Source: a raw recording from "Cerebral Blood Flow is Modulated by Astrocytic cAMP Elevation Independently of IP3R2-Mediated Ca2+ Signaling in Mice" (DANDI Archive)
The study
The authors ask whether a rise in cAMP in astrocytes, the cells that wrap the brain's blood vessels, changes vessel diameter, and whether that needs calcium release through the IP3 receptor type 2. A bacterial adenylyl cyclase that makes cAMP under blue light (bPAC) was expressed in mouse cortical astrocytes by AAV.

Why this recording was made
It is one of many, covering bPAC mice, control mice and IP3R2 knockouts, awake or anaesthetised; nobody chose it for what it shows. Here an awake 10-week-old male bPAC mouse gets one blue-light pulse, from 14.2 to 15.2 s. Somatosensory cortex is seen from above with a one-photon macroscope. Left: fluorescence of a red astrocyte calcium indicator (brighter when calcium rises); vessels are dark, single cells are not resolved. Right: smoothed change from the first 14 s (mid-grey none, white brighter, black dimmer; ±36.2%). The even flash during the pulse is light leak. Blood volume, movement and bleaching also change brightness; none was corrected. The clip is an excerpt, 0 to 89.4 s, 150 frames 0.6 s apart, each averaging three raw frames. Scale not recorded; the picture may be rotated or mirrored.

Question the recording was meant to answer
Does the astrocyte calcium signal change after the blue-light pulse, and if so when, where and in which direction?

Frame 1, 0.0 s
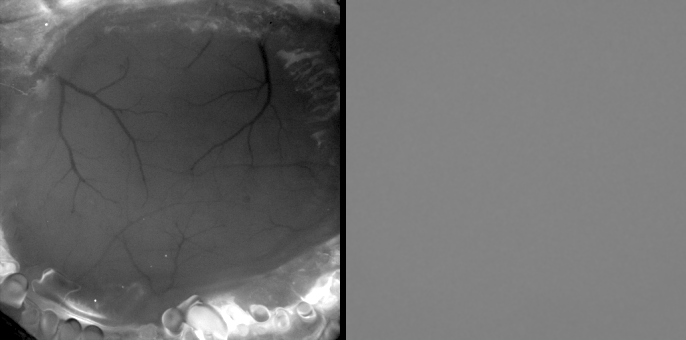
The astrocytes of this awake mouse's somatosensory cortex are at rest, before any light has driven cAMP production. They tile the tissue, and their endfeet wrap arterioles, capillaries and venules. The calcium indicator they carry gives the diffuse glow between the vessels, pooled from many cells and their fine processes. Pial vessels stand out dark because blood carries no indicator and haemoglobin absorbs light; their trees enter from the window's margins and taper toward the middle, but this contrast alone does not separate arteries from veins.

In astrocytes generally, Gq-coupled receptors, for instance for noradrenaline, generate IP3, which opens IP3R2 on the endoplasmic reticulum and releases calcium. cAMP is a separate messenger, acting through PKA and Epac, and whether it feeds into that calcium store is what the bPAC pulse will probe. bPAC makes cAMP within the cell, bypassing surface receptors, so a calcium rise would have to arise downstream of it, directly or through neighbouring cells and vessels.

For now the change map is almost uniformly mid-grey, so calcium signal across the cortex sits close to its pre-pulse average, with no local hot spot or wave. Spontaneous, arousal-linked calcium surges occur in awake mice, so the remaining baseline matters for judging any later response.

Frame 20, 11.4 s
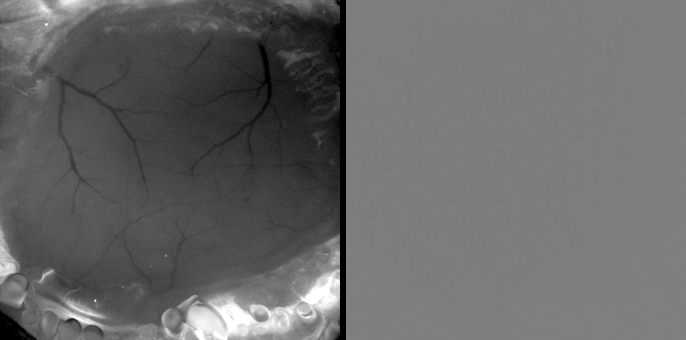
The astrocytes stay at rest through these 11 seconds. Calcium signal across the cortex hovers within about 1.5% of its average, with no hot spot, spreading wave or sustained rise, so no large spontaneous or arousal-linked surge has occurred yet. The small ups and downs are not flicker between frames: the whole cortex swells and fades smoothly, with crests near 6 and 10.2 s, and the surround follows only about half as strongly.

The vessels swing with it. The pial trees are least dark at 9.6 s and darkest at 11.4 s, by several per cent of their contrast, and the tissue brightens and then dims over the same seconds. A vessel that widens or holds more blood hides more astrocyte fluorescence, so small spontaneous changes in blood volume could drive both. In awake mice arterioles oscillate at around 0.1 Hz and dilate with arousal; these swings are faster, at roughly 4 s. A small shift of the brain in focus is also possible, since fine vessels look crisper now. Either way, it precedes the blue light, so bPAC did not cause it, and swings this weak after the pulse should not be read as astrocyte calcium.

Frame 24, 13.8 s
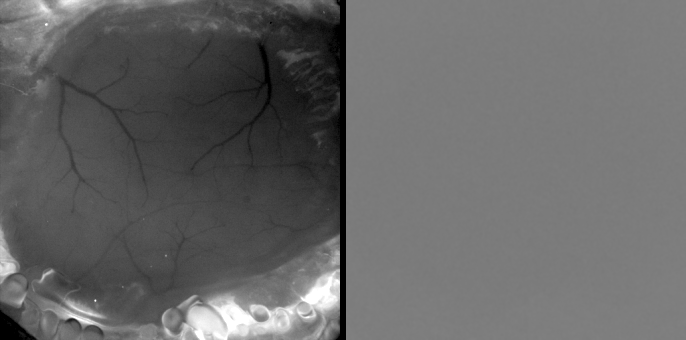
The astrocytes are still at rest in this last frame before the blue light, with no calcium rise anywhere in the cortex. The change map is featureless, so neither a local group of cells nor the astrocyte network as a whole has begun a surge. At most the whole cortex is a touch dimmer than its average, by about 1.3%, and has already begun to recover from a trough at 13.2 s. It dims about twice as much as the surround, so this looks like another of the slow swings seen earlier, probably in blood volume, more than bleaching or lamp drift.

The faint darkening of the pial trees at 11.4 s fades over the next second or so and is gone by 13.8 s, leaving the vessels at their baseline contrast. It was therefore transient, as expected from a brief swing in calibre or a small change of focus, and not the start of a lasting dilation.

The pulse thus reaches a quiet tissue: a later departure that is clearly larger than these fluctuations would not be the tail of a visible surge already under way, although a spontaneous one could still coincide with it.

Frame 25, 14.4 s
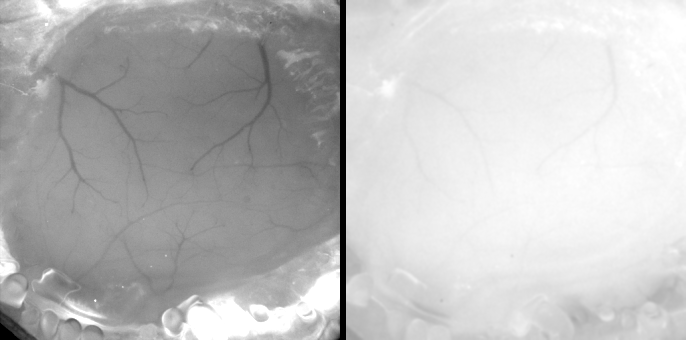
The blue light is now reaching the astrocytes, and bPAC has presumably begun converting ATP to cAMP inside them; neither the enzyme nor cAMP is visible here. In other work bPAC's flavin-binding domain switches on in well under a second, and the cyclase stays active for some ten seconds or more in darkness, so cAMP should keep building after this one-second pulse.

The jump in brightness cannot be read as calcium release. It appears within one frame, and the surround outside the cortex, which is not astrocyte tissue, brightens with it, as light leak would. Even the pial vessels brighten, only slightly less than the tissue, plausibly because haemoglobin absorbs some of the added light. They keep their course and show no obvious change in calibre.

Any calcium change is therefore hidden until the light goes off. Some red indicators also brighten briefly after blue light without calcium, so a response should be judged from what persists or develops later.

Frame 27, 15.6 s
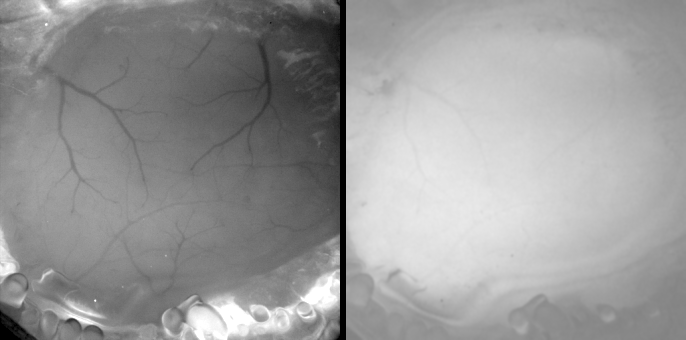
The astrocytes now carry a raised signal that outlasts the blue light. At 15.0 s, as the light ends, the cortex has already lost less brightness than the surround, which puts an excess of several per cent on it. By 15.6 s the surround has fallen most of the way back, but mid-cortex stands about 24% above baseline, so residual light leak is an unlikely cause. The elevation fills most of the window at once, strongest toward the side with the left-hand vessel tree and weaker around and beyond the right-hand one, with no spreading front. Uneven illumination or bPAC and indicator expression could produce that gradient.

One reading is calcium release in many astrocytes together, downstream of cAMP. Only about 1.4 s have passed since light onset, but that is not too fast for cAMP itself: in neurons, cAMP-gated currents peak about 1.2 s after a brief bPAC flash (PMC8522238). Blue light can also brighten some red indicators without calcium, which would be confined to indicator-bearing tissue too. This frame cannot separate the two: photoactivation should only decay from here, with a half-life near one second or less in R-GECO1 (PMC3586699), whereas further growth would favour calcium. A control mouse of this dataset, given the same pulse, shows the leak but no raised signal afterwards.

The pial vessels show no clear calibre change; their faint trace in the map fits slightly less brightening over blood than over tissue.

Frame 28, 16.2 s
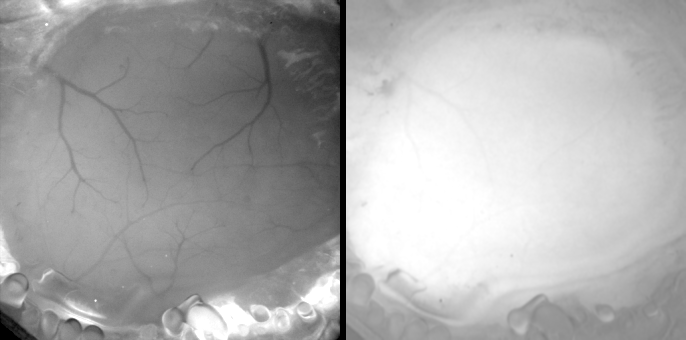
The astrocytes' calcium is probably rising: their signal keeps climbing about a second after the blue light went off. Photoactivated indicator should only have faded by now, so this growth makes calcium the better reading, though some photoactivation may still contribute. The surround outside the cortex brightens far less, which argues against a lamp change, and less blood would have to unmask implausibly much fluorescence while the pial vessels show no clear change in calibre.

Nearly the whole window rises together, most around and beyond the left-hand vessel tree, where the map reaches its ceiling of about +36% and hides any further gain. The same gradient as before simply steepens, without a travelling front, so many astrocytes are probably being driven in parallel rather than recruited cell to cell.

The drive could be cAMP acting within the cells, perhaps through IP3R2. Alternatively, the flash may have startled the mouse: in other work, arousal-released noradrenaline evokes widespread astrocyte calcium within seconds. This recording alone cannot separate them.

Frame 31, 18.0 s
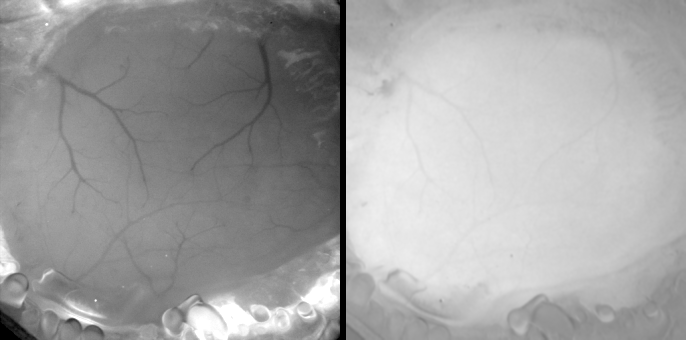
The astrocytes' calcium rise has peaked and is already falling, probably because release is slowing while SERCA and plasma-membrane pumps clear the cytosol. The map is at its ceiling around the left-hand vessel tree at 16.8 s, but the fluorescence beside it is not, and it puts the peak there: about 38% above baseline around and below the left-hand tree and about 23% beyond the right-hand one. The signal drops by 17.4 s and again by 18.0 s. It recedes across the cortex together, with no front, yet remains far above baseline and still strongest on the same side.

bPAC is known to stay active for many seconds in darkness, so cAMP is probably still elevated. If so, calcium does not simply follow cAMP: release may be self-limiting, for instance through IP3-receptor inactivation, or the drive may have been a brief arousal.

The mouse moves at the peak. By 16.8 s the brain and the bone around it have shifted sideways together by a fraction of a vessel's width, and about half of that shift is undone by 18.0 s. Calcium was already rising before the main shift, so this movement did not start it, though an aroused animal could account for both. The pial trees stand out as brightening less than the tissue, but their calibre does not clearly change.

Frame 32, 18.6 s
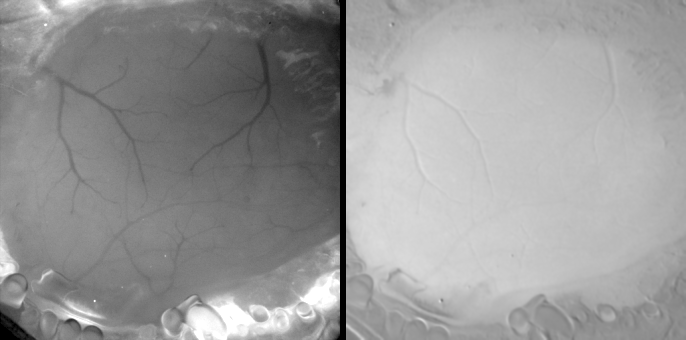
The astrocytes' calcium keeps falling across the whole cortex, with the signal dropping clearly again within 0.6 s, to about 60% of its peak on the side with the left-hand vessel tree. The decline is still shared, without a front, and that side stays highest. Cytosolic clearance is probably now outpacing release in most cells, though calcium remains well above its pre-pulse level.

The mouse moves again, and in the opposite sense. Each large pial vessel now carries a dark edge on one side and a bright edge on the other, as a sideways shift would produce; dilation would darken both margins. The brain has passed its resting place and sits displaced to the other side. Structures outside the cortex show similar paired edges, so the whole head probably moved, not just the brain beneath the window. Such a small shift cannot readily explain the even fall in signal.

Movement fits an aroused animal and keeps the noradrenaline explanation open. Its main displacements came at and after the calcium peak, when the signal had already been climbing for about a second or more, so they do not show that arousal triggered the rise.

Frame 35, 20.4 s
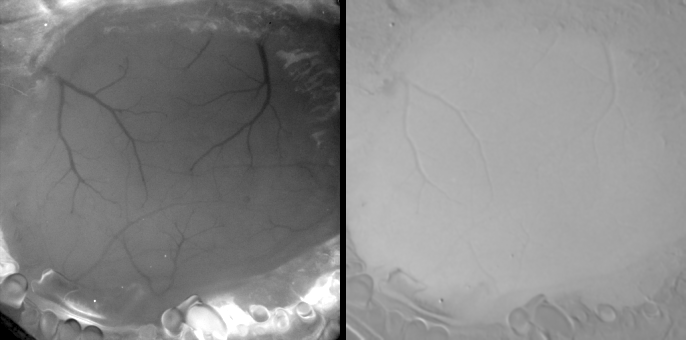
The astrocytes' calcium transient is now well into its decline. The signal drops at each step from 18.6 to 20.4 s, and the cortex stands only modestly above the surround, still highest around the left-hand vessel tree and below it. All regions sink together, so clearance is probably proceeding in parallel in many cells, with SERCA and plasma-membrane pumps outpacing any remaining release. The drop comes while bPAC is probably still active, which strengthens the earlier point that calcium does not simply track cAMP.

The paired edges along the pial vessels persist at a similar spacing, so the animal apparently remains slightly displaced rather than having twitched and returned. The dark edges have become a little more prominent as the bright ones weaken, which a slight dilation could explain, but so could movement. Neither margin has clearly moved outward. Extra blood in unresolved vessels could still contribute to the tissue's dimming, so the calcium decay may be somewhat slower than it looks.

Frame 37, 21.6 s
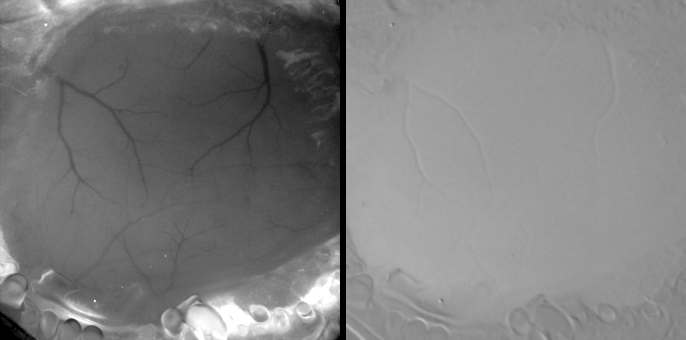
The astrocytes' calcium is well down toward its pre-pulse level, about 7 s after the light came on, but roughly a quarter of the peak remains: some 11% above baseline around and below the left-hand vessel tree and 6% beyond the right-hand one. The signal falls at 21.0 and only slightly further at 21.6 s. The whole window still sinks together, and the gap between the two sides narrows in step with the fall, as expected if the cells that rose most also have most to clear. No region holds a plateau and no second release begins, so pumps are probably continuing the clearance while cAMP may still be high.

The pial vessels give no support to a growing dilation. Their paired edges persist, so the small displacement remains, but the dark edges that had looked more prominent at 20.4 s are no stronger now and seem fainter. Added blood hiding fluorescence is therefore an unlikely main cause of this last fall, although unresolved vessels could still contribute.

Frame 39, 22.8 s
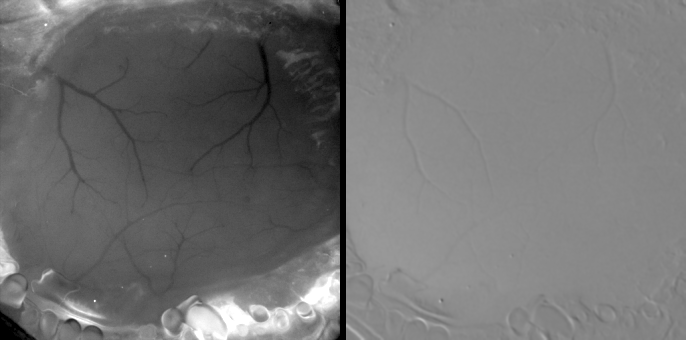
The astrocytes' calcium is almost back to its pre-pulse level, about 8 s after the light came on. The signal drops again at 22.2 and 22.8 s, leaving the cortex barely above the surround, with only a faint excess on the side that rose most. No region holds a plateau or starts a second release, so the main response was a single transient shared across the window, probably ended by pumps while some cAMP persists.

The vessels now deserve attention. The dark traces along the left-hand tree strengthen, and a finer oblique vessel below it emerges as a dark line without a clear bright partner, which sideways movement alone explains poorly. This could be early dilation or added blood, perhaps following the astrocyte calcium or arousal. However, fine vessels also look crisper, as at 11.4 s before any blue light, so a focus shift fits equally well. Only persistence or clear widening would favour dilation; added blood could also slightly exaggerate this last fall.

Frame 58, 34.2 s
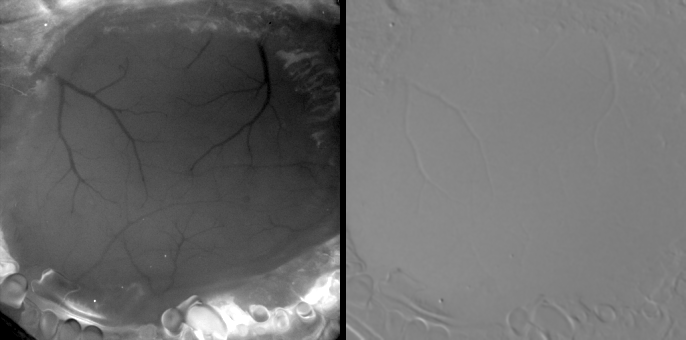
The astrocytes have settled close to their pre-pulse calcium level, though not evenly. The excess drains slowly between 22.8 and about 25 s. After that the cortex beyond the right-hand vessel tree stays at or just below baseline, while the side that had risen most keeps a small excess of about 2–3% up to 34.2 s. The surround on that side is also up, by about 1%, so only part of this excess need be calcium. The fast fall with a slow tail is what pumps would produce as calcium nears rest; bleaching would hide such a tail, not create it. No second release, oscillation or clear undershoot appears by 20 s after the light came on. bPAC activity and cAMP are probably waning by now, but neither is visible.

The possible dilation at 22.8 s is not sustained. The oblique vessel's dark line has largely faded by 24.6 s, returns faintly at 28.8 s and is gone again by 34.2 s, which fits small focus shifts or spontaneous vasomotion better than a lasting response. The large pial vessels keep their paired edges and their width, so the animal still sits slightly displaced.

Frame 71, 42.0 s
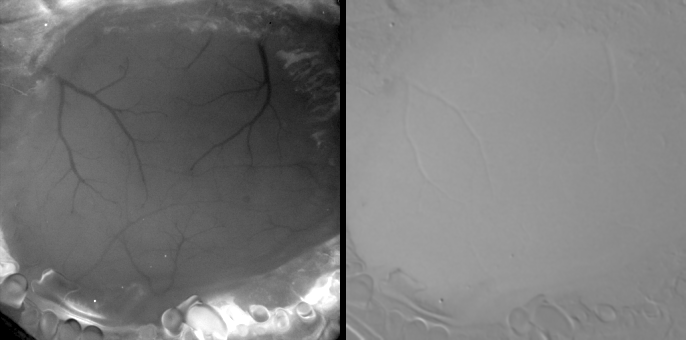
The astrocytes probably begin a second calcium rise at the end of this interval, about 27 s after the light came on. On the side with the left-hand vessel tree their signal creeps up from about 3% to 4% above baseline by 40.8 s, then climbs faster at 41.4 s and reaches about 9% at 42.0 s; beyond the right-hand tree it goes from baseline to about 3%. The rise covers most of the window at once, stronger toward the left-hand tree and below it, with no front. The surround brightens about a third as much, in proportion to its share of the first transient, so scattered cortical light is a likelier reason than the lamp.

The mouse moves as the signal climbs: at 42.0 s the brain and the bone around it slide part of the way back toward their original position. Movement and calcium starting together suggest a common drive, such as noradrenaline release during spontaneous arousal. A delayed effect of the bPAC pulse is possible, but the long quiet gap makes a direct link less compelling. No narrowing of the vessels is evident, though reduced blood volume could still unmask some fluorescence. Continued growth would favour calcium.

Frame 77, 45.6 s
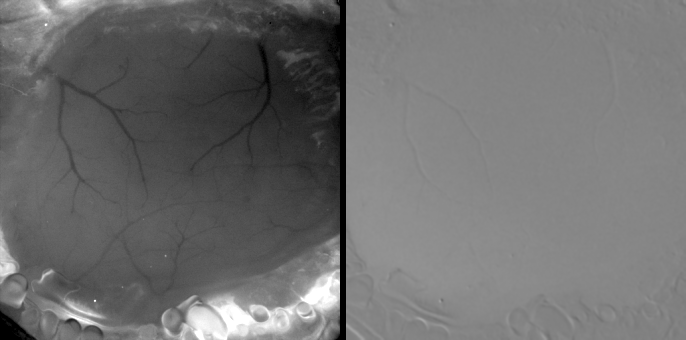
The astrocytes complete a second, smaller calcium transient. Their signal keeps growing through 42.6 s, peaks at about 43.2 s, some 13% above baseline around and below the left-hand vessel tree and 7% beyond the right-hand one, and falls stepwise to where it stood before the rise by 45.6 s. Growth over successive frames, much weaker in the surround, supports calcium over flicker. The window rises and sinks together without a front, so release and pump clearance are probably synchronised across many cells by a shared input. A similar gradient in both events may reflect where indicator or responsive cells are densest.

No blue light accompanies this event, so photoactivation cannot explain it. The animal's small movement continues to 42.6 s, during the climb, which makes spontaneous arousal with noradrenaline release a good candidate; a late cAMP effect remains possible. It shows that this cortex can produce a shared transient without a concurrent pulse, here about a third as large as the first.

The vessels' dark edges look slightly stronger by 45.6 s, but fine vessels are also crisper, so focus could explain this as well as slight dilation.

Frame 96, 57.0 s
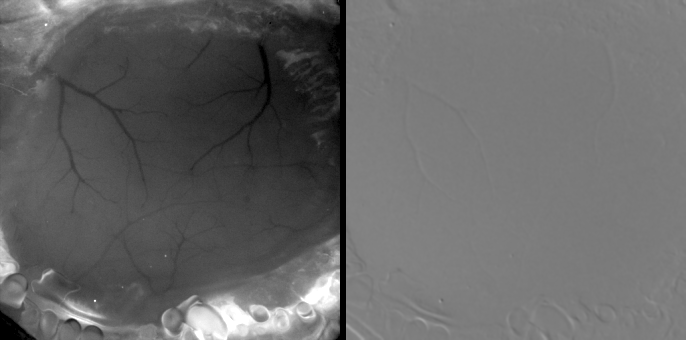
The astrocytes' window-wide signal swings twice more in this interval and ends at or slightly below its pre-pulse level. The second event's excess is gone by 46.8–47.4 s. The cortex then brightens to about 4% above baseline around the left-hand vessel tree at 49.2 s, returns to baseline at 51.6 s, brightens by as much again at 52.8 s and is back by 54.6 s. Each swing builds and fades over several frames, covers the window without a front and leans toward the side that responded before, so these are real shared fluctuations and not flicker.

Their cause is less clear than for the second event. The pial vessels darken as the second event ends, up to about 46.8 s, lose contrast as each swing crests and darken again in between. Less blood over the tissue at each crest would unmask fluorescence in this way, so vasomotion could produce much of the swing, with or without a weak calcium release. The swings come a few seconds apart, like the smaller ones before the pulse.

By more than 40 s after the light came on, bPAC is probably back in its dark state, and no sustained calcium elevation has followed it. The vessels show no lasting widening, and the animal stays slightly displaced.

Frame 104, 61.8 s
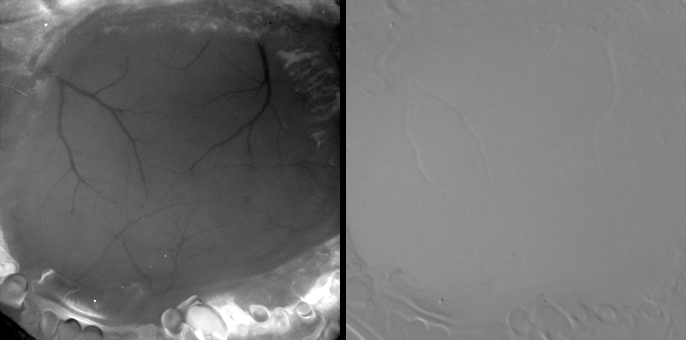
The astrocytes probably start another small shared rise at the end of this interval, about 47 s after the light came on. Their signal stays near its pre-pulse level to about 60.6 s, lifts by 61.2 s and reaches about 5% above baseline around the left-hand vessel tree at 61.8 s. It spreads over most of the window without a front, strongest around and below that tree, as in the earlier events. That recurring pattern fits a common drive acting on the same responsive or best-labelled cells.

The rise is so far no larger than the swings at 49.2 and 52.8 s by more than about 1%, and it may be another of them. With no blue light and bPAC probably inactive by now, spontaneous fluctuation, for instance noradrenaline release with arousal, is more plausible than delayed cAMP signalling.

The pial vessels lose contrast and their bright edges strengthen as the tissue brightens, as they did in those swings. A small drop in blood volume or slight narrowing could therefore contribute, although no calibre change is clear.

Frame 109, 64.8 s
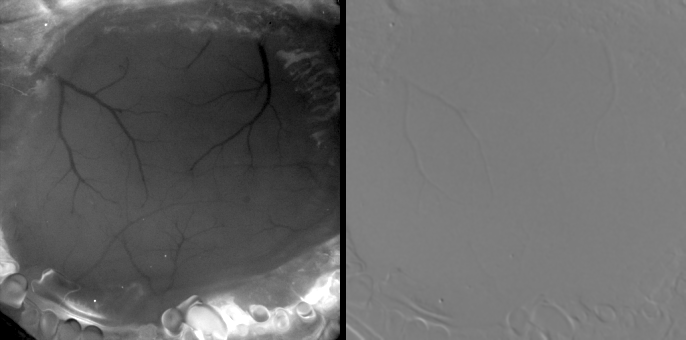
The astrocytes' latest shared rise stays small and brief. Their signal peaks near 62.4 s at about 5% above baseline around the left-hand vessel tree, then sinks across the window together and slips marginally below its pre-pulse level by 64.8 s. If this is calcium, a short release synchronised across many cells has been cleared within about two seconds, much like the second transient but less than half its size, and only slightly larger than the swings at 49.2 and 52.8 s. With bPAC probably inactive, spontaneous arousal remains a likelier drive than cAMP.

Blood could account for more of this event than of the first. As the tissue dims, the bright edges along the pial vessels weaken, their dark edges strengthen, and fine branches of the left-hand tree appear as dark lines. Vessels filling or dilating slightly after a brief narrowing would hide fluorescence in just this order. The same sequence, vessels pale as the tissue brightens and dark as it dims, accompanied the swings around 50 s, and a similar darkening followed the second rise, so arousal may drive both cells and vessels. However, fine vessels also look crisper, so focus remains an alternative, and no widening is clear.

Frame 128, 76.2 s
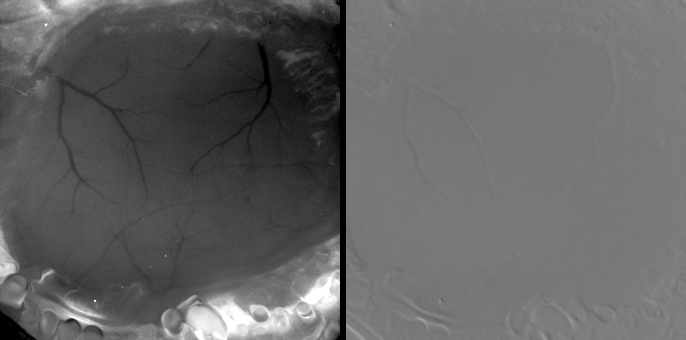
The astrocytes stay quiet through this interval, with no further shared rise up to about 62 s after the light came on. Their signal sinks slowly to about 3% below its pre-pulse level from about 70.2 to 73.2 s and recovers to about 2% below by 76.2 s. The dip is spread across the window, and the surround dims by about 2% over the same time, so bleaching or the lamp probably explains more than half of it. The remaining 1% or so could be a small calcium undershoot or slightly more blood over the tissue, and the partial recovery means bleaching alone is not the whole story.

Most pial vessels argue against a lasting dilation: the fine dark branches seen at 64.8 s weaken by 66.6 s and come and go faintly afterward, while the paired edges along most large vessels keep their spacing. One stretch is probably an exception. The lower part of the left limb of the left-hand tree, just above its fork, slowly widens from about 68 s, by some 7–8% at 76.2 s, and both its margins move outward, which the animal's small displacement would not cause. This local dilation, if real, comes nearly a minute after the pulse and without any calcium rise beside it.

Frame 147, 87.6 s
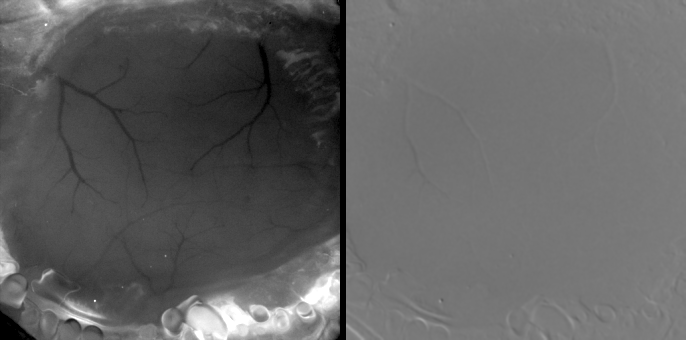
The astrocytes remain quiet up to about 73 s after the light came on, with no further shared rise. From about 79.8 s the cortex around the left-hand vessel tree is 3–4% below baseline and stays so, while beyond the right-hand tree it is about 2% down, no more than the surround. Bleaching or the lamp therefore explains much of the dimness; slightly more blood over the left side or calcium just below rest could explain the remainder.

The lower left limb of the left-hand vessel tree keeps dilating, probably. The stretch above its fork is now some 11% wider than before the pulse, both margins have moved outward, and it stands as a dark line with little bright partner; fine branches at the fork show as dark lines with it from about 84.0 s. A shift would move both margins the same way and a change of focus should affect its neighbours, but the other large pial vessels keep their paired edges and their width. So local a change, more than a minute after the pulse, may be spontaneous vasomotion.

The blue pulse was therefore followed by one large, window-wide transient lasting several seconds, not a sustained rise. One weaker transient about a third its size and three smaller swings came later without light, so shared fluctuations also arise spontaneously or late. Attributing the first to cAMP or IP3R2, and not to arousal or a direct light effect, needs the control and knockout recordings.

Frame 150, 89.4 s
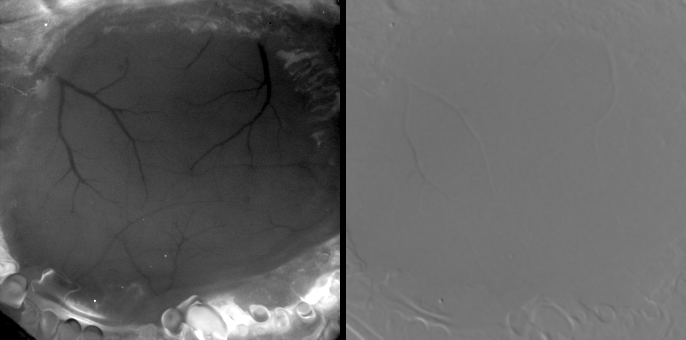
The astrocytes did not visibly change in these last two seconds: the cortex stays a trace dimmer than its pre-pulse level, with no new shared rise. Any further dimming by 89.4 s is well under 1%. The surround is about 2% down as well, so bleaching or the lamp probably accounts for much of the deficit, with slightly more blood or calcium just below rest as candidates for the extra dimness around the left-hand vessel tree.

Most pial vessels keep the same paired edges and width. The lower left limb of the left-hand tree stays about 12% wider than before the pulse, with dark branches at its fork, so its probable local dilation persists to the end. Nothing links it to the pulse, and the rest of the tree does not share it.

About 75 s after the light came on, calcium thus shows no lasting elevation and no late wave. If cAMP did drive the large first transient, it did not leave these cells in a persistently raised calcium state.

